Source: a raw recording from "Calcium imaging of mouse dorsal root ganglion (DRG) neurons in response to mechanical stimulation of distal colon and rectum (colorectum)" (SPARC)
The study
The authors image mouse dorsal root ganglia (DRGs) ex vivo, still connected to the distal colon and rectum, to map which sensory neurons respond to mechanical and chemical stimulation of the gut and where they lie.

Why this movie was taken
It is one of many recordings collected across animals, ganglia and stimuli, not selected for its content. It shows the L1 DRG of a male mouse, 23 weeks, zymosan group. VGLUT2 sensory neurons express GCaMP6f (brighter when calcium rises); widefield. Only a small share of a ganglion's neurons serve the colon. The stimulus, read from the file name, is probably graded colorectal distension (steps from 15 to 60 mmHg); onset times are not recorded. Top: fluorescence as deposited, reduced in size. Bottom: same field, aligned, each spot's rise over its baseline relative to its surroundings (black none, white 5%), lightly smoothed in space and time. It hides field-wide changes; focus shifts, movement or debris can light it up, and rings or crescents when the tissue shifts are probably dust on the optics. 175 frames, 0 to about 35 s (timed from this mouse's other recordings); one frame in 12 kept, so brief events can be missed. Scale not recorded.

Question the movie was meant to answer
Do any neurons in this ganglion change calcium during the recording, and if so which, when and for how long?

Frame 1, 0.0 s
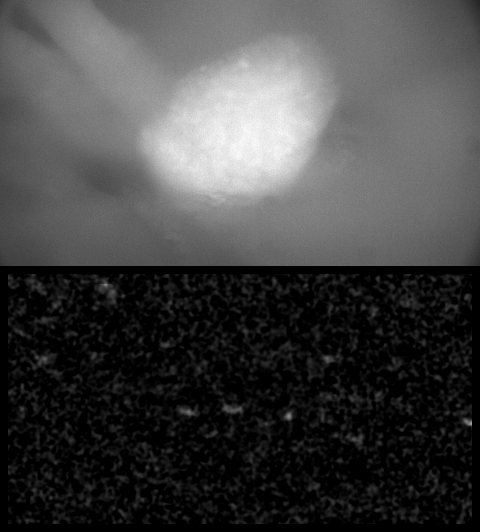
The L1 dorsal root ganglion is a packed cluster of sensory cell bodies, each sending one branch to peripheral tissue and another to the spinal cord. A few of its neurons reach the distal colon and rectum, probably through the lumbar splanchnic nerves. When distension stretches the gut wall, mechanically gated channels in their endings depolarise them and spikes travel toward the cord. Spikes that invade the soma open voltage-gated calcium channels, and GCaMP6f brightens within a fraction of a second, then fades more slowly as calcium is cleared. The probable pressure steps would separate low-threshold from high-threshold afferents; zymosan, used elsewhere to induce lasting colonic hypersensitivity, might shift those thresholds.

At the start, the ganglion glows as a mottled oval, with a paler nerve or root leading off one end. Resting GCaMP6f in many overlapping VGLUT2 neurons, plus out-of-focus light, probably produces that glow, so single somata are hard to resolve. No neuron is convincingly active. Three faint patches lie within the ganglion, but two are bars or crescents rather than round somata, and similar patches appear outside it, so tissue shift or dust is as likely as calcium. The compact third patch is a candidate only if it rises and decays in place.

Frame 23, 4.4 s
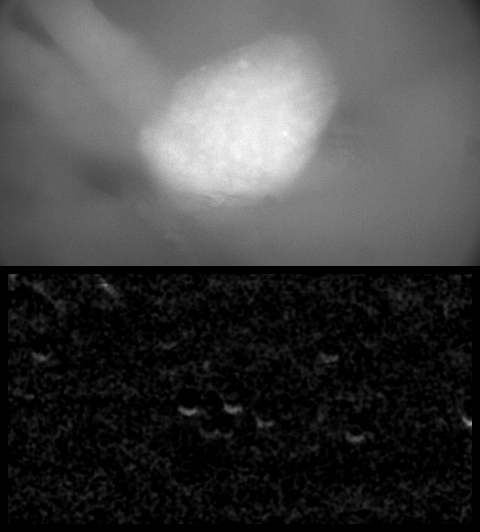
One neuron near the ganglion's flank is probably clearing calcium from activity that began before the recording, while a close neighbour begins to fill. The compact patch flagged earlier stays in place, halves by about 2.7 s and is no longer distinct at 4.4 s. Extrusion and reuptake after a burst could produce that decline, which is slower than GCaMP6f's decay after a single spike in other neurons. Because its rise was missed, it cannot be tied to distension; ongoing firing at a falling rate remains possible.

The neighbour, a small bright point in the same flank, rises from about 3.4 s and by 4.4 s is 4 to 5% brighter in raw fluorescence relative to its surroundings. Spots elsewhere in the ganglion do not change this way, so it is very probably a soma switching on. The relative-change map stays blank there, probably because its baseline for that spot lies above this level.

A soma at the ganglion's edge gives a brief, weak signal around 3.4 to 4.4 s, as after one or a few spikes. Another weak spot appears by about 3.8 s in the half nearer the nerve or root and is still tentative. The persistent, similarly oriented crescents, some below dark discs, lie both inside and outside the ganglion, as expected when tissue shifts behind dust. No population response is visible.

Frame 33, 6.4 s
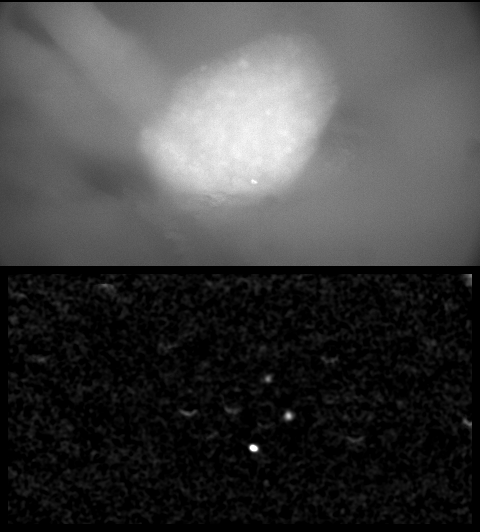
Three neurons take up calcium within about a second, the strongest responses so far. The edge soma, which flickered around 3.8 s, and a dimmer soma deeper in the ganglion both begin by about 5.0 s; the edge soma exceeds the map's 5% ceiling by about 6 s. The flank soma whose patch faded earlier brightens again in the same place from about 5.8 s and is still rising at 6.4 s. I call them the first (edge), second (flank) and third (deeper) somata. All three stay compact and fixed, and each also brightens in raw fluorescence.

Signals that build over several frames suggest repeated spikes adding calcium faster than the soma clears it. The ganglion shifts slightly at about 5.4 to 5.6 s, when the dust crescents weaken, perhaps because the gut is filling. The first and third somata are already rising 0.4 to 0.6 s earlier and the second follows, so the visible shift did not trigger all three. Different pressure thresholds could still stagger them, since stretch may begin before the ganglion visibly moves; C-fibre conduction over a few centimetres would account for only about a tenth of a second. Spontaneous firing remains possible.

The bright point at 4.4 s coincides with none of these three and stays slightly raised. Most of the ganglion stays quiet, as expected if few neurons serve the colon.

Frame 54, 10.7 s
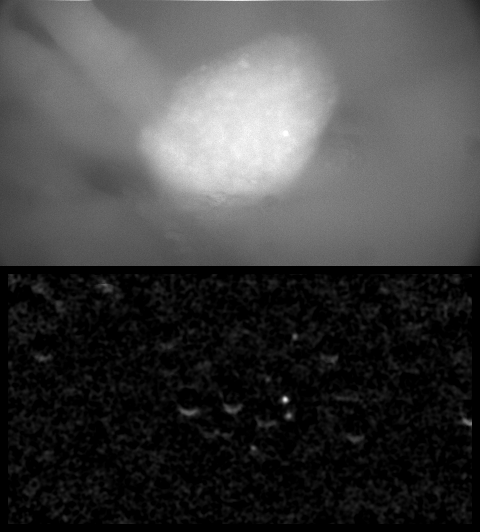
Two more neurons become strongly active while the first three clear calcium, so activity passes through a small set of cells without becoming a shared, sustained response. A fourth soma, toward the opposite side of the ganglion from the edge cell, starts by 7.6 s, peaks near 9.1 s and is dim by 10.7 s. A fifth, beside the second, jumps at about 8.7 to 8.9 s in raw fluorescence and is bright in the map by 10.7 s. It is the point first seen brightening at 4.4 s, which stayed 2 to 4% above its starting level in between, so this is a second, stronger bout of firing.

The second soma declines from about 7 s but turns up again after 10.1 s. The edge soma falls mainly after 8.0 s. The third dips near 8.0 s, peaks again around 9 s, probably after a second burst, and is then dim.

The ganglion holds its small displacement from about 5.6 to 10.4 s, then moves back. If that is one pressure step, the fourth and fifth somata began roughly 2 and 3 s into a steady hold, and the first and third were fading before it ended. Independent bursts explain that order more easily than rising pressure recruiting successive thresholds, though slow recruitment under maintained stretch is possible.

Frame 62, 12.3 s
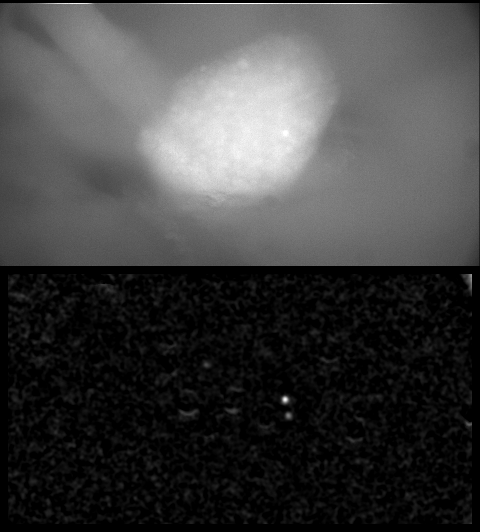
Two neighbouring neurons hold raised calcium while the rest of the active set turns over. The fifth soma stays bright through 12.3 s, with a dip around 11.3 to 11.5 s and a recovery by 12.1 s, small enough to be only a change in firing rate. Beside it, the second soma does more than persist: its calcium, which had fallen until about 10.1 s, climbs by about half again to a second peak near 11.5 s. That means fresh spikes rather than slow clearance, and it happens while the ganglion is back near its starting position, so it is hard to credit to maintained gut stretch.

The fourth soma and the edge soma fade to near background by about 12.3 s, and the third is lost too. A weak, compact signal in the half of the ganglion nearer the nerve or root strengthens from about 11 s, peaks near 11.9 s and is fading at 12.3 s. It lies well away from the third soma and at the site of the weak spot seen around 3.8 to 5 s, so it is probably a sixth neuron bursting again.

The paired somata persist as the dust crescents weaken from 12.0 s, when the ganglion begins to shift again; this further supports neuronal calcium. Their proximity alone does not show coupling or a shared target.

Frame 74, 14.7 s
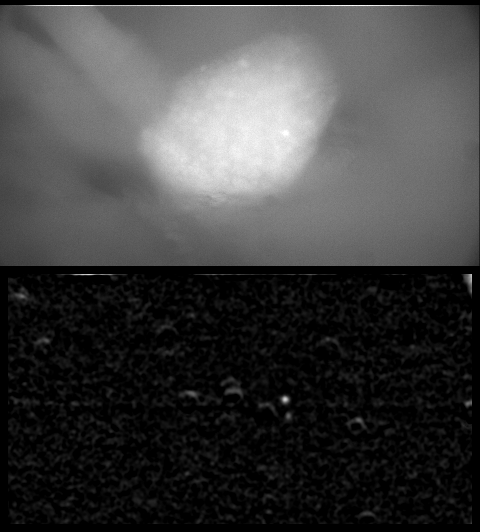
The active set narrows to the two neighbouring neurons, and the second fires a third burst. The second soma dims to about 12.9 s, brightens again to a peak near 13.9 s in both the map and raw fluorescence, then falls by 14.7 s. New spikes must have added calcium, so slow clearance or smoothly adapting firing does not describe it. The fifth soma dips near 13.5 s, recovers by about 14.5 s and is only a little dimmer at 14.7 s than at 12.3 s. The two therefore fluctuate around a raised level, as expected from irregular firing.

The probable sixth responder fades into the background by about 13.7 s, consistent with a brief burst; its decline spans the tissue movement, so its exact end is uncertain.

The ganglion shifts between about 12.0 and 12.3 s, in the same direction as at 5.5 s but further, and holds there to 14.7 s. The earlier displacement lasted about 5 s; a closely similar preparation uses 5 s pressure steps of 15, 30, 45 and 60 mmHg (PMC6513768). The shift may therefore mark a second step. If so, it recruits no new strong responder, and the second soma's burst comes more than a second after the shift begins.

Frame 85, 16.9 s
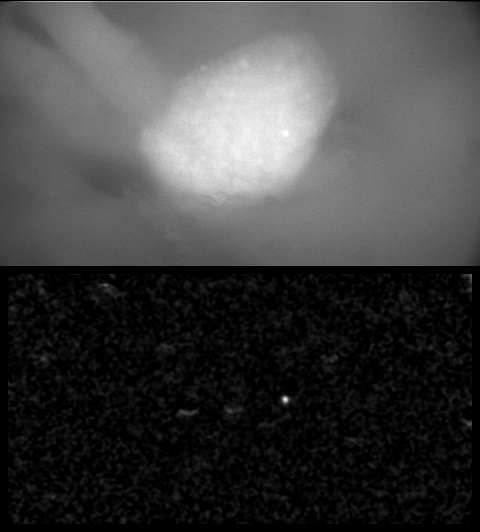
The active set shrinks to one neuron, as the second soma finishes clearing its calcium and the fifth keeps its level raised. The second soma falls steadily from its burst near 13.9 s and is lost by 16.9 s, about 11 s after its renewed firing began. Its decline runs through the held displacement, before the ganglion starts back at about 16.9 s, so firing slowed or stopped without waiting for the tissue to relax.

The fifth soma dims slightly to about 15.9 s, then recovers by 16.7 s, just before that shift, and is clear and compact at 16.9 s. A rise before the movement points to a modest increase in firing rather than better focus, and renewed calcium entry fits better than slow clearance. In raw fluorescence the cell sits at the display ceiling, so only the map can show these changes.

The second displacement also lasted about 5 s, which strengthens the idea that these shifts mark pressure steps. The neighbours' different time courses then argue against both simply following the stretch. No new responder is convincing.

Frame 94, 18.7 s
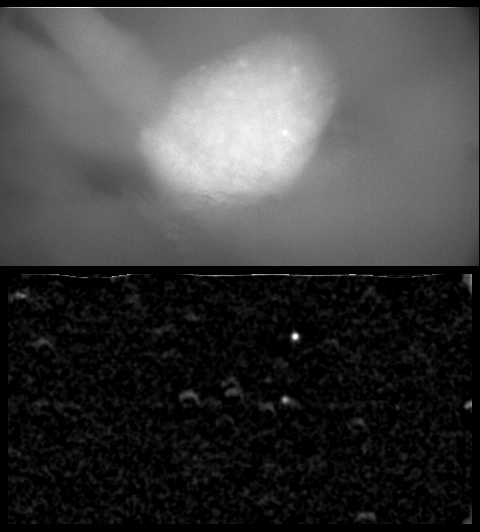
The fourth soma fires again while the fifth slowly loses calcium. At the same place near the ganglion's margin, away from the nerve or root, a signal emerges by about 17.2 s, nears the map's ceiling by 17.9 s and stays there through 18.7 s. It also stands out in raw fluorescence. A rise over roughly 0.8 s followed by a plateau suggests a spike train rather than a single spike, and its size and rise resemble this cell's burst near 9 s.

The timing argues against rising pressure as the trigger. The burst begins just after the ganglion has moved back, about 1.3 s before the next, larger shift at 18.5 s; the cell's first burst began about 2 s into a held displacement. Spontaneous bursting fits both more simply than a fixed pressure threshold.

The fifth soma dims by about a quarter over this interval, consistent with slower firing, and shows no shared onset with the fourth. A weak, compact signal at the third soma's place around 18.1 to 18.7 s may be a few spikes, but it straddles the shift and stays tentative. The dust crescents reverse by 18.7 s while the fourth soma stays compact, supporting calcium entry.

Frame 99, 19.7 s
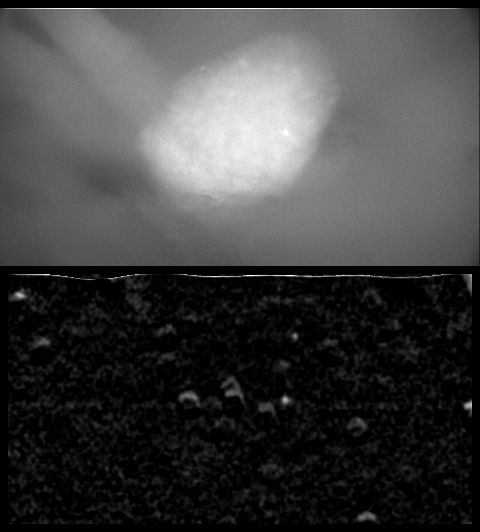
The fourth soma has probably stopped firing and is clearing its calcium, while the fifth holds its raised level. The fourth is still bright at 18.9 s, then fades steadily to a small dim spot by 19.7 s, and its point in raw fluorescence weakens with it. A signal lasting a little over 2 s before this fall fits a short spike train followed by calcium extrusion and buffering. The map's ceiling may hide an earlier start to the decline. The ganglion stays displaced as the signal falls, so neither the start nor the end of this burst follows the tissue shift.

The fifth soma regains a compact outline and is, if anything, slightly brighter by 19.7 s, about 11 s after its strong rise, so its slow loss of calcium has paused. Low-rate firing is more likely than clearance alone, although the strengthening dust crescents leave room for a movement contribution. A faint, diffuse patch between the two cells is too weak to call a response.

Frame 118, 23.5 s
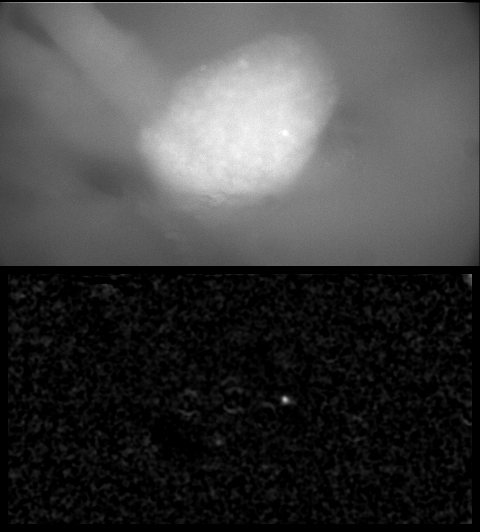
The fifth soma is still holding raised calcium, about 15 s after its strong rise, and is the only clear responder. Its signal dips by about a quarter to 22.5 s and then recovers, starting before the ganglion moves back at about 23.4 s, so the recovery is not simply a movement effect. A level held this long is hard to explain by clearance after one burst; ongoing, fluctuating firing is more likely.

The fourth soma finishes clearing its calcium by about 21 s and does not fire again visibly. The third gives at most a faint flicker near 22 s. A compact spot nearer the opposite flank appears around 21.5 to 21.9 s and again from 22.7 s, still visible at 23.5 s, with small rises of 1 to 2% in raw fluorescence. It is probably a weakly active neuron, late in the held displacement.

That displacement, from 18.5 to about 23.4 s, is the third of about 5 s and the largest so far. Onsets 6.5 s apart and growing size make graded pressure steps the likely cause; other distension recordings of this ganglion show the same sequence, and a mucosal shear recording lacks it. If so, none of the strong responders has fired in step with the stimulus. The diffuse patch between the fourth and fifth somata fades with the crescents, so it was probably movement.

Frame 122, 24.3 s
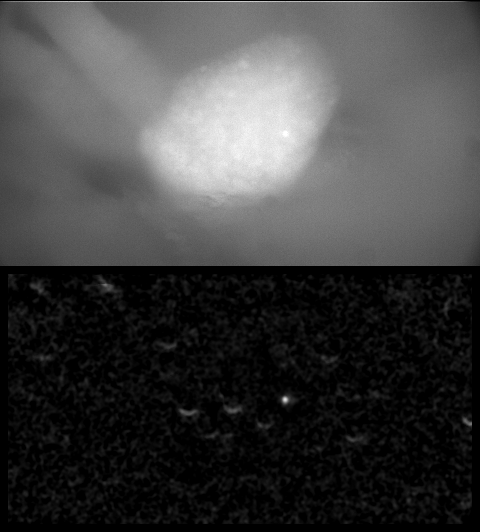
The fifth soma keeps its calcium raised, now more than 15 s after its strong rise, and no other neuron joins it. Its signal brightens a little from 23.5 to 23.9 s and then holds to 24.3 s, while the dust crescents return as the ganglion settles toward its starting position. Because the rise began before the tissue moved back and holds afterwards, a modest increase in firing is the likelier reason. The lack of decay supports continuing calcium entry that roughly balances extrusion. If the third displacement marked a pressure step, its release neither silences nor starts this cell, which favours firing independent of stretch.

The spot near the opposite flank fades over about 0.8 s and is lost by 24.3 s. Such a gradual loss in a fixed place fits calcium clearance, though the tissue is settling over the same period, so the cell remains only probable. Diffuse patches along the nerve or root strengthen together with the crescents, which favours tissue displacement over axonal calcium.

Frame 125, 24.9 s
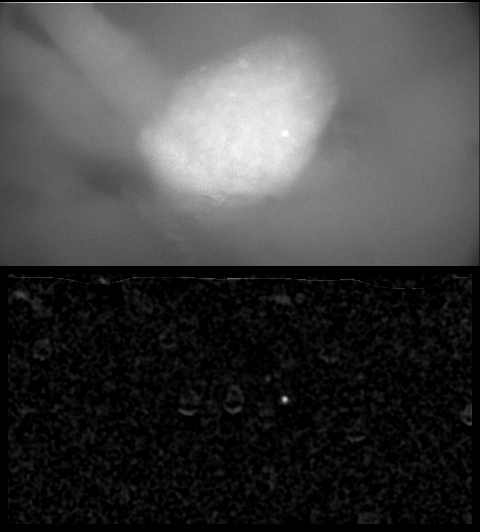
The fifth soma continues to hold raised calcium, about 16 s after its strong rise, while the third soma begins to fire again. The fifth dims only slightly by 24.9 s and stays compact, so calcium entry still roughly matches extrusion, most simply through continued spiking.

A faint spot appears at the third soma's exact place, on the nerve or root side of the fifth, by 24.7 to 24.9 s. Raw fluorescence there rises by about 2% over the same frames. The return of a compact signal where a soma was active from 5 to 10 s makes renewed calcium entry much likelier than background flicker.

The dust crescents weaken and partly open into rings at 24.9 s, the first sign of another tissue shift, about 6.5 s after the previous one began. If these shifts mark pressure steps, the third soma rises at almost the same moment as a new step, perhaps slightly before the ganglion visibly moves. The rest of the ganglion stays quiet.

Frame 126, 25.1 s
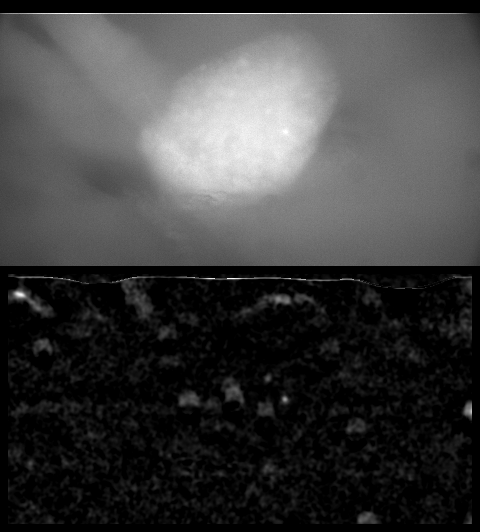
The third soma keeps filling with calcium as the ganglion is displaced abruptly. Its compact signal strengthens within about 0.2 s, in the map and raw fluorescence, continuing a rise that was under way before this jump. Movement therefore did not create it, although a shared cause is possible.

The jump is the fourth and largest so far, in the same direction as those at about 5.5, 12.0 and 18.5 s. Its timing and size fit the last of four graded pressure steps pulling on the attached nerve, which is likelier than a gut contraction: a closely similar preparation bathes the gut in nifedipine (PMC6513768), which suppresses contraction of gut muscle. The dust crescents flip and fill into broad patches, and the ganglion's margin and the nerve or root light up along their edges. Those patches lie inside and outside the ganglion alike, so they report tissue movement rather than calcium in axons or somata.

The fifth soma remains compact but is dimmer in both the map and raw fluorescence. Because the drop coincides with the jump, blur or a focus change may contribute, although slower firing is possible.

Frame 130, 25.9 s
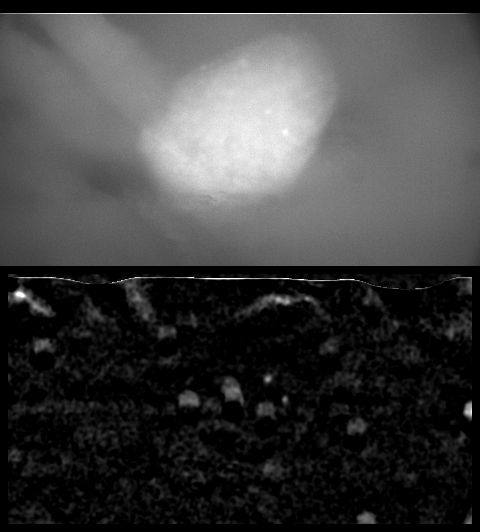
The third soma, on the fifth's nerve or root side, fires strongly again: the faint spot seen at 24.9 s is clear by 25.3 s and levels off near 25.7 to 25.9 s, with a bright point in raw fluorescence. The crescents and edge patches largely hold their pattern, meaning the tissue stays displaced, yet this spot keeps growing as a compact point in the same place, so calcium entry is the better explanation. A build-up over roughly a second suggests repeated spikes.

The same cell began its first long response near 5.0 s, close to the first and smallest shift, and this one begins with the fourth and largest. It showed no comparable response at the second and only a doubtful flicker near the third. An afferent simply following pressure should have fired at all the larger steps, so the link to distension is suggestive at most.

The fifth soma is dimmer in the map after the jump and falls only slightly further by 25.9 s. It remains bright in raw fluorescence, but there it is near the display ceiling, which hides modest changes. No wider population response is visible.

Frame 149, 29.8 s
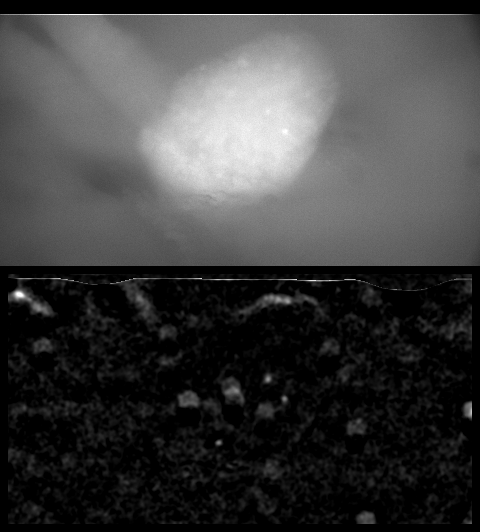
The third soma keeps its calcium raised in repeated waves, the fifth dims and recovers, and a neuron near the opposite flank fires two short bursts. The third stays compact but dips near 27.1 s, peaks at 27.8 s, dips again near 29.3 s and is rising at 29.8 s. Calcium that swings about every 2 s fits successive spike trains rather than one burst fading.

The fifth soma falls to about half by 27.6 s, then roughly doubles by 28.8 s and holds to 29.8 s, about 21 s after its strong rise. The ganglion stays displaced throughout, so a fall and recovery within that steady period probably reflect slower and then faster firing.

The compact spot near the opposite flank rises from 28.0 s, peaks at 28.4 s, is almost gone by 29.0 to 29.2 s and returns in the same place by 29.6 s. Raw fluorescence there jumps by about 3 to 4% each time, more than at quiet spots elsewhere in the ganglion. It is also the place of the weak spot seen around 22 to 23.5 s. This is a convincing active neuron: brief bursts with rapid clearance. Firing only late in the two largest displacements would suit a high-threshold afferent, but two occasions are too few to say. Patches along the nerve or root remain best explained by displacement.

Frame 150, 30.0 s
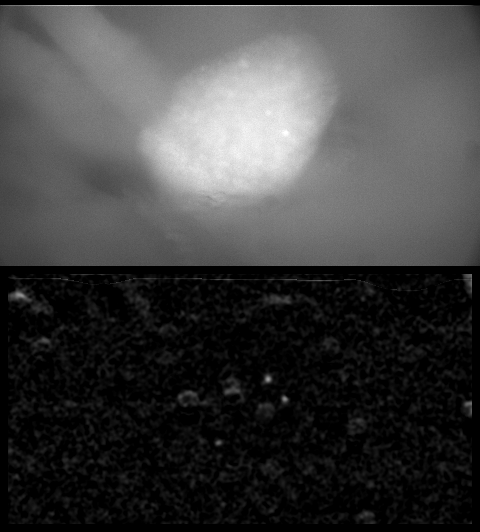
Three neurons keep their calcium raised as the ganglion moves back toward its earlier position. Over about 0.2 s the dust patches shrink into faint rings and crescents, and the patches along the nerve or root fade with them, supporting displacement rather than axonal calcium as their source.

The fifth soma and the third, on its nerve or root side, stay compact and in place, so their signals are very probably calcium maintained by continued firing. Both look slightly brighter in the map, continuing the third's existing rise; the shift back produces no jump in either. The fifth's earlier dimming was therefore not simply a loss of focus in the displaced position.

The neuron near the opposite flank also outlasts the shift, a little dimmer as its second burst begins to clear. The displacement that began near 25.0 s thus ends after about 5 s, like the three before it, as expected if a distension step is released. None of these cells switches off with it, so their firing is not simply held up by gut stretch.

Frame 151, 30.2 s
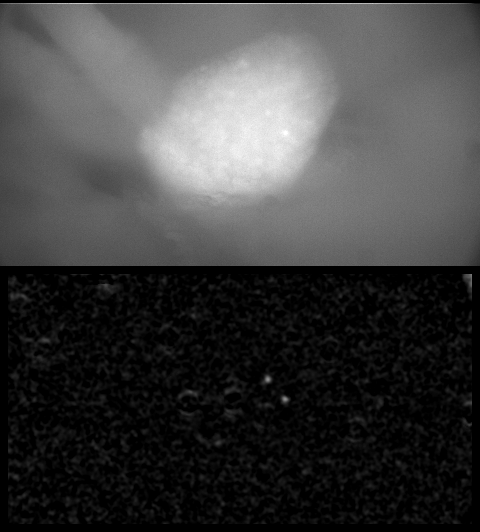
The fifth and third somata keep their calcium raised as the ganglion settles further back, while the neuron near the opposite flank clears its burst. The first two stay compact in the map with little change in brightness, as the dust rings thin to paired arcs and the patches along the nerve or root nearly vanish. With less displacement to confound them, continued firing in both cells remains the best reading.

The flank neuron is dimmer again, having fallen by about half since 29.8 s. Its burst lasted under a second and its first one also cleared within about 0.8 s, so calcium extrusion and buffering at the same pace explain the fall without needing movement. The curved streak beside it is dust and separate from the cell. No new soma switches on, so relaxation of the tissue brings no visible off-response.

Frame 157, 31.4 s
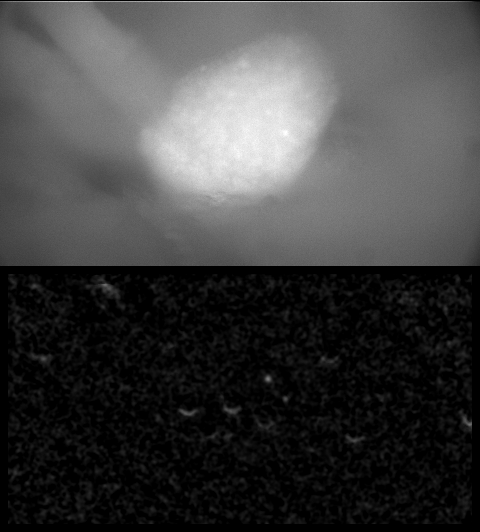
The third and fifth somata diverge: the third dips and recovers, while the fifth loses much of its relative signal. The third falls to about 30.8 s and climbs again by 31.4 s, another of its waves, more than 6 s after it resumed firing. The fifth declines steadily to a faint spot at 31.4 s, more than 22 s after its strong rise. Slower firing, letting extrusion outpace calcium entry, explains the fifth's fall best: the large displacement ended near 30.0 s without changing it, and its neighbour's recovery argues against a uniform loss of focus. It still looks bright in raw fluorescence, where the display ceiling masks modest losses, so this is not yet a full switch-off.

The neuron near the opposite flank finishes clearing its second burst by about 30.6 to 30.8 s. A weak spot at 30.8 and 31.0 s lies some distance from it, beside a returning dust crescent, so it is probably movement and not another burst. No new soma switches on.

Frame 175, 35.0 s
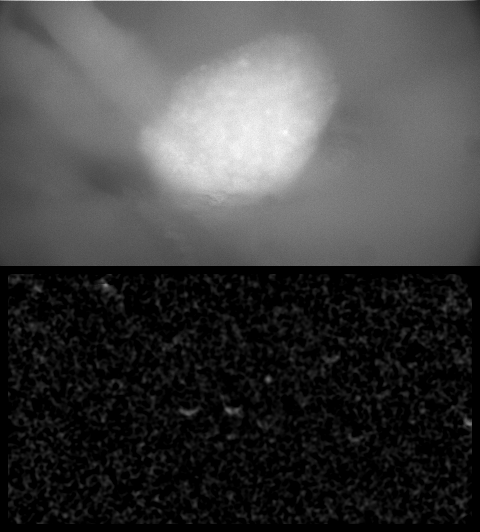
The third soma ends as the only clear responder, still firing in waves. It strengthens to a peak near 32.6 s, falls by about half to 34.4 s and brightens slightly again at 35.0 s, about 10 s after it resumed firing. Repeated spike trains at a falling rate would do this.

The fifth soma's relative signal is lost by about 32.0 s and returns only as a faint flicker around 33.8 to 34.4 s. Its point in raw fluorescence dims but at 35.0 s is still about 6% above its level in the first three seconds. It has therefore lost only part of its calcium; the map's baseline for this cell lies above its true starting level. Firing has probably slowed rather than stopped.

No new soma switches on. Across the recording, a small set of neurons was active at staggered times, some in bursts of 2 to 4 s and others for 10 s or more. The ganglion's four growing displacements, each about 5 s long and 6.5 s apart, probably mark the pressure steps. No strong responder fired at every step or stopped with one. That favours spontaneous or weakly stimulus-linked firing over a graded pressure response, although a pressure trace would be needed to settle it.

